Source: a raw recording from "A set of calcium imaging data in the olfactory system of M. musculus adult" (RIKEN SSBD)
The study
The authors use in vivo two-photon imaging in adult mice to compare activity during nasal airflow and during odors at several dilutions, in sensory neurons, their axon terminals in glomeruli, and mitral/tufted cells.

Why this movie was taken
It is one trial of a concentration series (guaiacol and acetophenone), collected to compare responses across dilutions; it was not chosen for what it shows. The mouse is tracheotomized, with artificial sniffing, one cycle per 0.6 s (inferred). GCaMP3 (brighter when calcium rises) reports mitral/tufted cells, inferred to be their dendrites in glomeruli. Odor: guaiacol 1:8100, inferred from the file label. Stimulus times are not recorded; onset at about 55 s is inferred from other trials. Both panels show the same 509 x 24 µm strip, 0.66 µm per pixel. Top: fluorescence in gray. Bottom: dF/F against the mean of 48-53 s, blurred 4 µm: black no change, red +30%, yellow +80%, white +150% or more, blue -25%, cyan -50%. Each of 207 frames averages 3 scans, 0.106 s apart, covering 48.0-69.8 s of a 73 s recording. No motion or bleaching correction, so drift can mimic signal.

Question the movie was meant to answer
Does calcium signal in the strip change around the inferred odor time at this dilution, and if so where, when and in which direction?

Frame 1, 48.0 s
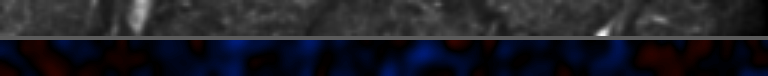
Mitral and tufted cells, the output neurons of the olfactory bulb, are near rest here, about 7 s before the inferred odor onset. Each typically sends one apical dendrite into a glomerulus, where its tuft receives glutamate from the axons of sensory neurons sharing one odorant receptor. Local interneurons inhibit both the axon terminals and the tufts, so an odor can raise calcium in some glomeruli and lower it in others. GCaMP3 reports calcium entering through voltage-gated channels and NMDA receptors, lagging the electrical activity.

The fine, mottled neuropil is probably dendritic tufts, in a strip long enough to cross several glomeruli. Two brighter elongated profiles may be thicker dendrites or strongly expressing cells, while the dark gaps could be vessels or unlabelled cells between glomeruli. Resting brightness reflects expression as well as calcium, so it does not identify active cells.

Calcium departs only weakly from baseline, in small patches of both signs with no glomerulus-sized domain standing out. Noise could produce this, as could the phase of the 0.6 s artificial sniff, since airflow alone can drive sensory neurons. The experiment asks whether dilute guaiacol adds a localized rise or fall to this background.

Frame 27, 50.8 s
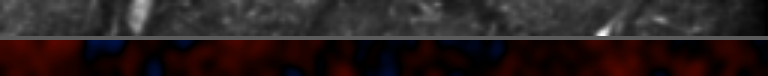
Mitral and tufted cells show no odor response, as expected about 4 s before the inferred odor onset, but their tufts already follow a regular rhythm. In the stretch between the thick profile and mid-strip, calcium swings about 7% above and below rest, peaking at 48.3, 49.0, 49.5, 50.1 and 50.8 s. The mild rise now spread across most of the strip is one of these peaks. A 0.6 s spacing matches the artificial sniff, and in other work the respiratory rhythm of the bulb arises mainly from pressure-sensitive sensory neurons [PMC8007577].

Most of the neuropil rises and falls almost together, as expected if many glomeruli receive airflow-driven input at once. The neuropil beside the oblique profile barely follows, wandering slowly within about 6% of rest, so a uniform change in laser power is unlikely. The tissue does not shift sideways with the rhythm, although slight movement in depth could add to it. A guaiacol response would have to outlast or exceed these swings.

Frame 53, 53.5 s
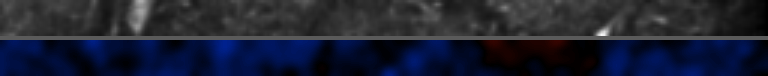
Mitral and tufted cell calcium is still cycling around rest, about 1.5 s before the inferred odor onset. The present dip across most of the strip, about 5-10% below baseline, is not inhibition by guaiacol: similar troughs at 51.1, 51.7, 52.2 and 52.9 s each reversed within about 0.3 s. The largest rise so far, at 51.9-52.0 s, reaches only about 13%, in tissue beyond the thin process.

The neuropil beside the bright oblique profile, some 80 µm long, behaves differently. It stays within about 5% of rest and is slightly above it now, while its neighbors swing twice as far. That size fits one glomerulus whose tufts share a sensory input with weak airflow drive, or with a different sniff phase. Peaks at 51.3, 51.9, 52.6 and 53.1 s keep the spacing of the artificial sniff, which supports airflow locking. The dendrites hold their position in the plane, but movement in depth at each sniff remains possible.

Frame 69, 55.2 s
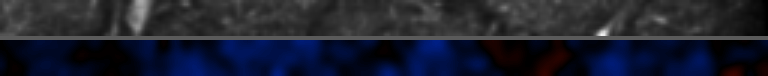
Mitral and tufted cell calcium keeps the same rhythm. Across much of the strip it dips at 53.5, 54.0, 54.7 and 55.2 s, with rises at 53.8, 54.3 and 54.9 s, all within about 10% of baseline. Three cycles in 1.7 s match the 0.6 s artificial sniff, which strengthens the case for airflow locking. Probably each sniff drives sensory axons to release glutamate onto the tufts, and calcium falls back between sniffs.

The neuropil between the two bright profiles is not uniform. Its stretch nearest the thick profile swings most consistently, whereas the stretch beside the oblique profile changes by only 1-3%, slightly above baseline at the dips and weaker or reversed at 53.8 and 54.3 s. That fits a glomerulus with little airflow drive, and perhaps another sniff phase.

Movement in depth remains a rival, although so fixed a period points to the pump rather than to the mouse's own breathing. At 55.2 s, around the inferred odor onset, no change exceeds this rhythm, so no guaiacol response is evident yet.

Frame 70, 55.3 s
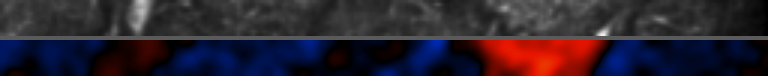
Mitral and tufted cells in one glomerulus-sized stretch, beside the oblique profile, have just switched on together: within one 0.1 s frame, their calcium signal jumps from near baseline to roughly 25-40% above it. The neuropil brightens directly too. This exceeds the earlier swings and fits the inferred odor time, so it is the first good candidate for a guaiacol response.

The active domain, about 60-85 µm wide, coincides with the stretch that kept its own sniff phase, which supports reading it as a separate glomerulus. Probably a sniff carrying guaiacol made its sensory axons release glutamate nearly synchronously, and the tufts depolarized, opening calcium channels. The sharp borders fit tufts confined to one glomerulus.

Motion is now a weak explanation, because the profiles stay put and neighboring neuropil does not rise. Its mild dip was already present at 55.2 s, so it is not evidence of lateral inhibition. A spontaneous burst remains possible until the rise persists or repeats with sniffs.

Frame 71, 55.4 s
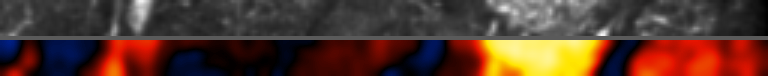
The first glomerulus strengthens its response: calcium in its mitral and tufted cell tufts climbs from about 25-40% to roughly 80-110% above baseline in one 0.1 s frame. Its borders barely move, so more calcium is building up in the same tufts rather than activity spreading outward. Continued sensory input and GCaMP3's own slow rise probably both contribute.

Neuropil on the far side of the oblique profile now joins in, swinging from slightly below baseline to about 20-30% above it across some 80 µm. A narrow gap near baseline separates the two domains, which suggests a second glomerulus with weaker or later input. A weaker response would also take longer to become visible, so the 0.1 s lag need not be a true neural delay.

The thin process climbs to about 37% and the thick profile to about 20%, far beyond the few-percent airflow swings they showed before, so both are probably joining the odor response. A fine branched process also appears at the strip's far end. The middle of the strip rises by only about 10%, which a sniff-locked rise due about now could still explain.

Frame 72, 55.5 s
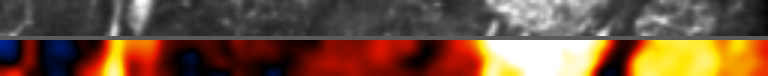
Mitral and tufted cells in both glomeruli are still accumulating calcium, as expected while sensory axons keep depolarizing their tufts. The first glomerulus passes about 150% above baseline over much of its width, where the change map saturates. Across the oblique profile, the second domain reaches roughly 60-90%, lower toward its far side.

The second domain is retracing the first's climb about one frame later. This favors a genuinely later start over a merely weaker response, perhaps because its sensory axons need more guaiacol to fire, though these few frames cannot settle it.

The gap between them stays within about 10% of baseline, so stray light from the first cannot explain the second. On the first's other side, neuropil climbs to about 27%, and the middle neuropil to about 20%. Both now exceed their airflow swings of 2-3%, so weaker odor-driven input or out-of-focus light is likelier than a sniff peak. There is no sign of surround inhibition there.

The thin process beside the thick profile reaches about 90%, far beyond the earlier swings and without shifting sideways.

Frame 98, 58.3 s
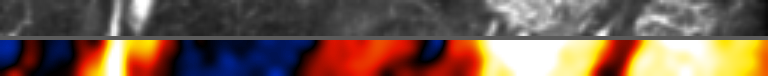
Both glomeruli now hold a strong response for almost 3 s across several sniffs, so a brief spontaneous burst no longer fits and a guaiacol response does. Calcium in the second peaks near 110% at 55.6 s, slips to about 94%, then passes 150% with the next sniff by 56.0 s. Both then rise and fall every 0.6 s, as expected if each sniff renews glutamate release before GCaMP3 can decay.

The first reaches about 220% at 56.0 s, but its sniff peaks shrink to about 187% by 58.0 s, probably as its axons adapt or release is inhibited. The second keeps peaking at 175-185%. At 58.3 s both are in a sniff trough.

The thin process holds near 160-170% and the thick profile near 50%, so both are probably responding dendrites. The middle neuropil reaches nearly 40% and eases below 30%. The stretch toward the thick profile loses most of its airflow rhythm: its peaks sink from about 7% above baseline to 2-3% below, while its troughs barely change. Inhibition of its airflow-driven input could do this.

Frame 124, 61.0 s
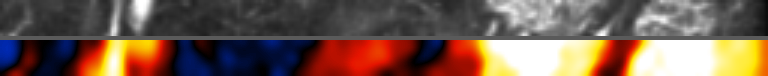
Both glomeruli hold their guaiacol response almost 6 s after it began, and each sniff still renews the sensory input to their mitral and tufted cell tufts: calcium peaks at 58.5, 59.1, 59.7, 60.3 and 60.9 s and dips in between. The two differ in how they last. The first's peaks sink from about 180% to 150% above baseline, roughly a third below its maximum, whereas the second's stay near 170%. Probably the first's sensory axons adapt, or inhibition grows at their terminals, while the second's drive is sustained.

The stretch toward the thick profile still follows the sniff, but with less than half its earlier swing, from about 4% to about 10% below baseline. Its airflow peaks are lost rather than its troughs deepened, which favors suppression of airflow-driven input over a simple downward shift or drift.

The middle neuropil falls to about 25%, and the thin process weakens modestly, perhaps as their input adapts.

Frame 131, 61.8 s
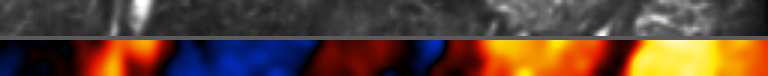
The guaiacol response is now weakening, fastest in the first glomerulus: calcium in its mitral and tufted cell tufts falls from nearly 150% above baseline to roughly 55%, pausing only briefly at 61.4-61.5 s and ending below its earlier sniff-phase lows. The second glomerulus sags by 61.3 s, recovers to about 135% at 61.5 s, and ends near 100%. Guaiacol probably still renews its input with a sniff, while the first's drive no longer keeps up with calcium clearance and GCaMP3 decay.

The stretch toward the thick profile dips about 11% at 61.2 s, eases to 5% below baseline at 61.5 s and dips 13% at 61.8 s, matching a 0.6 s sniff. Tissue beyond the thin process, whose rhythm had nearly vanished during the odor, rises to about 9% at 61.4-61.5 s. Airflow drive therefore continues, making a halt in sniffing an unlikely cause. Odor washout or sensory adaptation fits better, with the second glomerulus perhaps more sensitive to the remaining guaiacol; offset time is unrecorded.

The thin process and middle neuropil fall by about half, which favors a shared loss of input.

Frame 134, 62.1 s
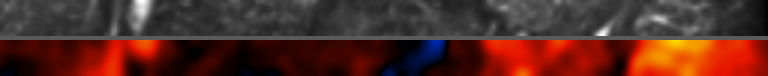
The two responding glomeruli are losing guaiacol drive: calcium in their mitral and tufted cell tufts falls in every frame, to about 25% above baseline in the first and 50% in the second. The second had partly recovered at 61.5 s, but it does not do so now, one 0.6 s sniff later. Probably too little glutamate is released to offset calcium clearance and GCaMP3 decay. The thin process falls alongside them, to about 30%.

The stretch toward the thick profile does the opposite. It is still about 11% below baseline at 61.9 s, then climbs to about 4% above it by 62.1 s, its first rise above baseline since shortly after the odor response began. Tissue beyond the thin process rises too, to about 7%. This sniff-timed rise suggests that airflow still drives these tufts while the odor input wanes.

Recovery as the odor response fades favors odor-linked suppression over steady drift, perhaps through local interneurons, but one sniff peak cannot establish it. A small patch beside the first glomerulus stays below baseline, so any release is not uniform.

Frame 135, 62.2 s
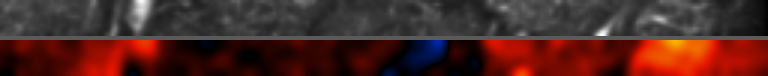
Mitral and tufted cell tufts in both glomeruli keep losing calcium, with no sign that a new sniff is renewing the guaiacol input. The first glomerulus falls to roughly 15-30% above baseline over most of its width, and the second to about 25-60%, strongest in its core. Since 61.8 s the first has lost more than half its signal in about 0.4 s. In other work GCaMP3 itself takes a few hundred milliseconds to decay, so this fall is probably close to what the sensor would show if sensory drive had almost stopped. The low sniff phase suggested at 61.8 s is therefore not the main cause.

The stretch toward the thick profile slips from slightly above baseline to near it, so its rise may have been a passing sniff peak; whether its mean has recovered remains open. The small patch beside the first glomerulus stays below baseline, through lingering inhibition or drift. The thin process weakens only slightly.

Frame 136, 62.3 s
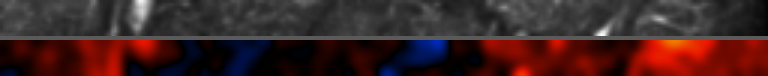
Mitral and tufted cell tufts are still clearing calcium, but in smaller steps, as expected when GCaMP3 decays toward rest with little new guaiacol input. The first glomerulus is down to about 10-20% above baseline and patchy, still above the few-percent swings this tissue showed before the odor, but nearly over. The second keeps roughly 45-50% in its core, while its far flank falls from about 20% to near 16%. That core also held the highest signal at 62.2 s, so it may simply have more calcium left to clear, without any continuing drive.

The stretch toward the thick profile dips again, about 0.5 s after its 61.8 s low, close to one sniff. The dip is confined to small patches and much shallower than that low, which hints that its mean is recovering as the odor response ends, unless the trough is still to come. The patch beside the first glomerulus stays below baseline, and the thin process barely changes.

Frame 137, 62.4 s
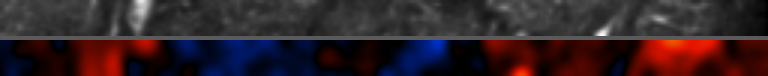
Mitral and tufted cells across much of the strip reach a low point together, probably a sniff trough added to the fading guaiacol response. The stretch toward the thick profile drops from near baseline to about 6% below it, or 10% in places, over some 80 µm, and tissue beyond the thin process slips from a mild rise to near baseline. The trough hinted at in the last note was therefore still to come. It falls about 0.6 s after the 61.8 s low, which supports continued airflow drive, and it is only half as deep. Slight movement in depth could also lower such a wide area.

The first glomerulus keeps only a patchy 5-12% above baseline, apart from one small brighter spot. The second glomerulus holds about 30-40% in its core, while its far flank sinks below 10%. This fits residual calcium clearing from the most strongly driven tufts, with no sign of renewed odor input. The thin process hardly changes.

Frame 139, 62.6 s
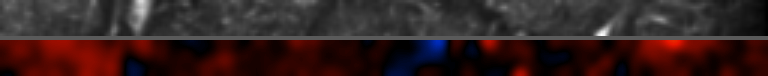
Mitral and tufted cells toward and beyond the thick profile rise together again, probably on the next artificial sniff. The stretch toward the thick profile lingers about 4% below baseline at 62.5 s, then reaches about 5% above it by 62.6 s, while tissue beyond the thin process climbs to about 12%. Both last peaked near 62.1-62.2 s, roughly one sniff ago, so airflow drive appears to continue.

The tufts that responded to guaiacol do not join in. The first glomerulus falls to about 4%, with patches at or below baseline, and the second drops from about 20% to 10% on average, with more left in its core. The thin process also slips to about 12%. These opposite changes argue against a uniform shift in light or focus, and indicate little renewed odor input.

The stretch's shallower trough and second peak above baseline favor recovery from its odor-period depression. The small patch beside the first glomerulus has not recovered.

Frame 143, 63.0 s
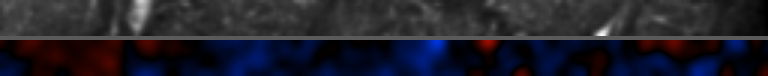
Mitral and tufted cell tufts go through another sniff-timed rise and fall, and the guaiacol response no longer stands out from it. The stretch toward the thick profile reaches about 8-11% above baseline at 62.7-62.8 s, then drops to about 5% below by 63.0 s, one 0.6 s sniff after its 62.4 s low. Tissue beyond the thin process falls with it, from about 13% to near baseline. The stretch has regained the size of its pre-odor swing, which supports recovery from the odor-period depression.

The first glomerulus slips patchily below baseline from 62.9 s. The second loses most of its core signal by 62.9 s and ends as a mixture of small rises and dips, so guaiacol-driven input has probably ceased. Such a broad fall could also include movement in depth.

The small patch beside the first glomerulus remains about 12% below baseline on average. It had already sunk that far just before the odor response began, which suggests drift rather than odor-linked inhibition.

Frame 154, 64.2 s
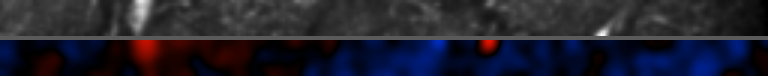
Mitral and tufted cells on both sides of the thick profile now follow the artificial sniff, with no guaiacol response left. Between the thick profile and mid-strip, tufts rise about 17-18% above baseline at 63.3 and 63.9 s and fall almost to baseline at 63.7 and 64.2 s. Tissue beyond the thin process rises and falls with them, more weakly in the second cycle. Its swing in this stretch is at least as large as before the odor and more than twice that during it. The troughs stay at baseline or just above, so the mean has passed recovery, perhaps as rebound from odor-linked inhibition, though slow focus drift could add to it.

The two guaiacol-responsive glomeruli stay mostly 3-8% below baseline and barely join the rhythm. The first hardly did so before the odor either, but the second had followed airflow clearly, so its weak rhythm is a change. Adapted sensory axons or lingering inhibition could mute its tufts. The small patch beside the first glomerulus holds almost constant through every sniff, as drift would predict.

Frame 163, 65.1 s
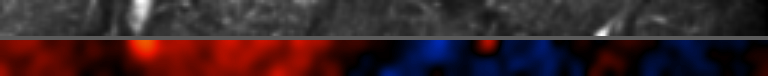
Mitral and tufted cells around the thick profile keep a strong airflow rhythm now that the odor response has faded. Between the thick profile and mid-strip, calcium rises from near baseline at 64.3 s to about 20% above it at 64.5 s, returns close to baseline by 64.8 s and rises again to about 18% by 65.1 s. Peaks 0.6 s apart match the artificial sniff, and tissue beyond the thin process follows, more strongly the second time. Probably airflow alone makes these tufts' sensory axons release glutamate. The peaks are more than twice as high as before the odor while the troughs stay at baseline, as rebound or regained sensitivity would predict.

The rise stops at a fairly sharp mid-strip border, favoring glomerular input over uniform motion. Each rise vanishes in about 0.3 s, which GCaMP3's decay, near 0.2 s in beating heart cells [PMC4630588], would allow without movement in depth.

Both guaiacol-responsive glomeruli stay mostly below baseline, the second easing slightly at each peak; lasting depression and drift remain unresolved.

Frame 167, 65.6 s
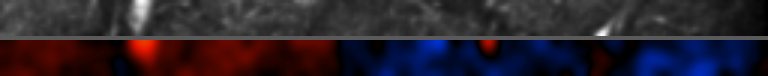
Mitral and tufted cells around the thick profile complete another airflow cycle. Between that profile and mid-strip, calcium falls in steps from about 18% above baseline at 65.1 s to just below it at 65.5 s, then rises to about 8% by 65.6 s. A decline over 0.3-0.4 s followed by a quicker rise fits sniff-timed glutamate release and slower calcium clearance, and weakens the case for movement in depth. Tissue beyond the thin process broadly follows.

The second guaiacol-responsive glomerulus runs slightly behind, sinking to about 11% below baseline as its neighbors have begun to rise; the first stays about 5% low. A uniform light change cannot explain this, but a later sniff phase, lingering inhibition or local focus drift could.

The thick profile's upper part stays raised even at the trough, so its excess is slow rather than sniff-locked. The same excess follows guaiacol in companion trials but hardly follows acetophenone, so slow calcium in this dendrite or cell fits better than drift.

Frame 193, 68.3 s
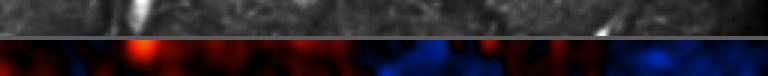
Mitral and tufted cells around the thick profile keep cycling with airflow, and there is no second guaiacol response. Between that profile and mid-strip, calcium peaks weakly at 66.3 s, about 7% above baseline, then regains 15-20% at 66.9, 67.5 and 68.1 s, falling near baseline in between. The 0.6 s spacing holds through the weak cycle, which suggests that the artificial sniff still drives these tufts.

At 66.2-66.4 s tissue beyond the thin process flares to about 26%, roughly twice its usual peak, on the same sniff that barely raises this stretch. Both still peak together, so timing does not separate them. One sniff probably recruited more input, or added spontaneous activity, in one group of glomeruli and less in the other; a change in light would not do both.

The first guaiacol-responsive glomerulus eases from about 5% below baseline to just above it by 68.3 s, which favors a fading after-effect or slow drift. The second stays roughly 10% low, so inhibition and drift remain open. The thick profile's excess, near 20%, persists through every phase.

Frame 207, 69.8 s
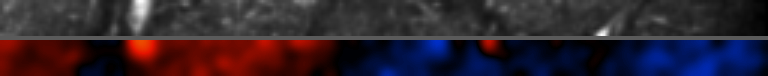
Mitral and tufted cells around the thick profile end the movie still following airflow, with no second guaiacol response. Between that profile and mid-strip, calcium reaches about 16% above baseline at 68.7 s, 18% at 69.3 s and 14% and rising at 69.8 s, falling to around baseline at 69.0 and 69.6 s. This is the 0.6 s sniff, and the middle peak nearly matches those near 65 s, so airflow drive has not run down. Tissue beyond the thin process mostly moves in step.

The first guaiacol-responsive glomerulus hovers within about 5% of baseline, above it until 69.4 s and slightly below at 69.6 s. The second stays about 12% low and only weakly follows the sniff; inhibition, adaptation and drift remain possible.

Overall, dilute guaiacol probably raised calcium strongly in two glomeruli and the thin process, and more weakly in the thick profile and middle neuropil, from about 55.3 to 62 s. Meanwhile the stretch toward the thick profile lost most of its airflow rhythm and then regained it, which fits odor-linked inhibition better than drift, although the cells responsible were not recorded.

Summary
Mitral and tufted cells receive glutamate from sensory axons on dendritic tufts in glomeruli; GCaMP3 reports the calcium that follows. Before 55.2 s, calcium in most of this strip cycled within about 10% of rest, every 0.60 s, probably driven by airflow in each artificial sniff. The rhythm keeps that period to the end.

At 55.3 s, tufts in a sharply bordered domain beside the oblique profile, probably one glomerulus, switched on together and passed 150% above baseline by 55.5 s, reaching about 220% at 56.0 s. A second domain across that profile followed about 0.1 s later, exceeded 150% by 56.0 s and peaked near 185%. The thin process rose to about 170%, the thick profile to about 50% and the middle neuropil to about 40%. Each sniff renewed the signal in both glomeruli, but the first's peaks fell by about a third by 61 s while the second's held. Meanwhile the stretch between the thick profile and mid-strip lost over half its airflow rhythm.

From about 61.2 s calcium fell, first in the first glomerulus, and the response had ended by 63.0 s. Afterward that stretch cycled strongly again, peaking 15-20% above baseline, while the second domain stayed below it.

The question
Yes: calcium rises strongly at the inferred odor time in two domains, each roughly 80 µm wide, flanking the oblique profile, and in the thin process; it rises more weakly in the thick profile and middle neuropil, where out-of-focus light may contribute. The rise starts between 55.2 and 55.3 s, reaches the second domain at 55.4 s, lasts to about 62 s and is gone by 63.0 s. The frames at 48.0, 55.4, 62.1 and 63.0 s show rest, onset, decay and end. Sharp borders and stationary profiles argue against motion.

Decreases are small: the stretch toward the thick profile averages about 5% below baseline during the response. Its return in every companion trial, reversing after the odor each time, makes steady drift unlikely. Guaiacol as the cause is inferred, because stimulus times are unrecorded. Companion trials show onset about 0.1 s earlier at 1:2700 and about 0.2 s earlier at 1:900.

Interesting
1. The second glomerulus starts about one frame later yet outlasts the first: at 62.1 s it holds about 50% against 25%, and its sniff peaks fell 6% against 30%. The same contrast in adaptation appears at 1:2700 and 1:900, and the lag disappears at 1:100, so its sensory axons may need more guaiacol but adapt less. The order is clear, the cause uncertain. Imaging sensory axon terminals across dilutions could test it.

2. Tufts between the thick profile and mid-strip lose their airflow peaks during the odor, with swings shrinking from about 7% to 3% while troughs barely deepen, then rebound to 9% around a raised mean. All companion trials repeat this. Odor-recruited interneurons could block airflow-driven input; in other work, glomeruli activated early suppress mitral and tufted cells of later ones [PMC12236928]. Confidence is moderate. Blank-air trials and local GABA receptor block would help.

3. After the odor, the second glomerulus follows airflow only half as strongly as before and stays about 10% low, whereas the first barely followed it even beforehand. The weakening recurs at 1:2700 and 1:900 but is milder after acetophenone. The thick profile's slow excess likewise follows guaiacol but hardly acetophenone. Adapted axons, lingering inhibition or slow calcium could explain these after-effects; drift is less likely but not excluded. Longer recordings with a calcium-independent reference dye could separate these causes.

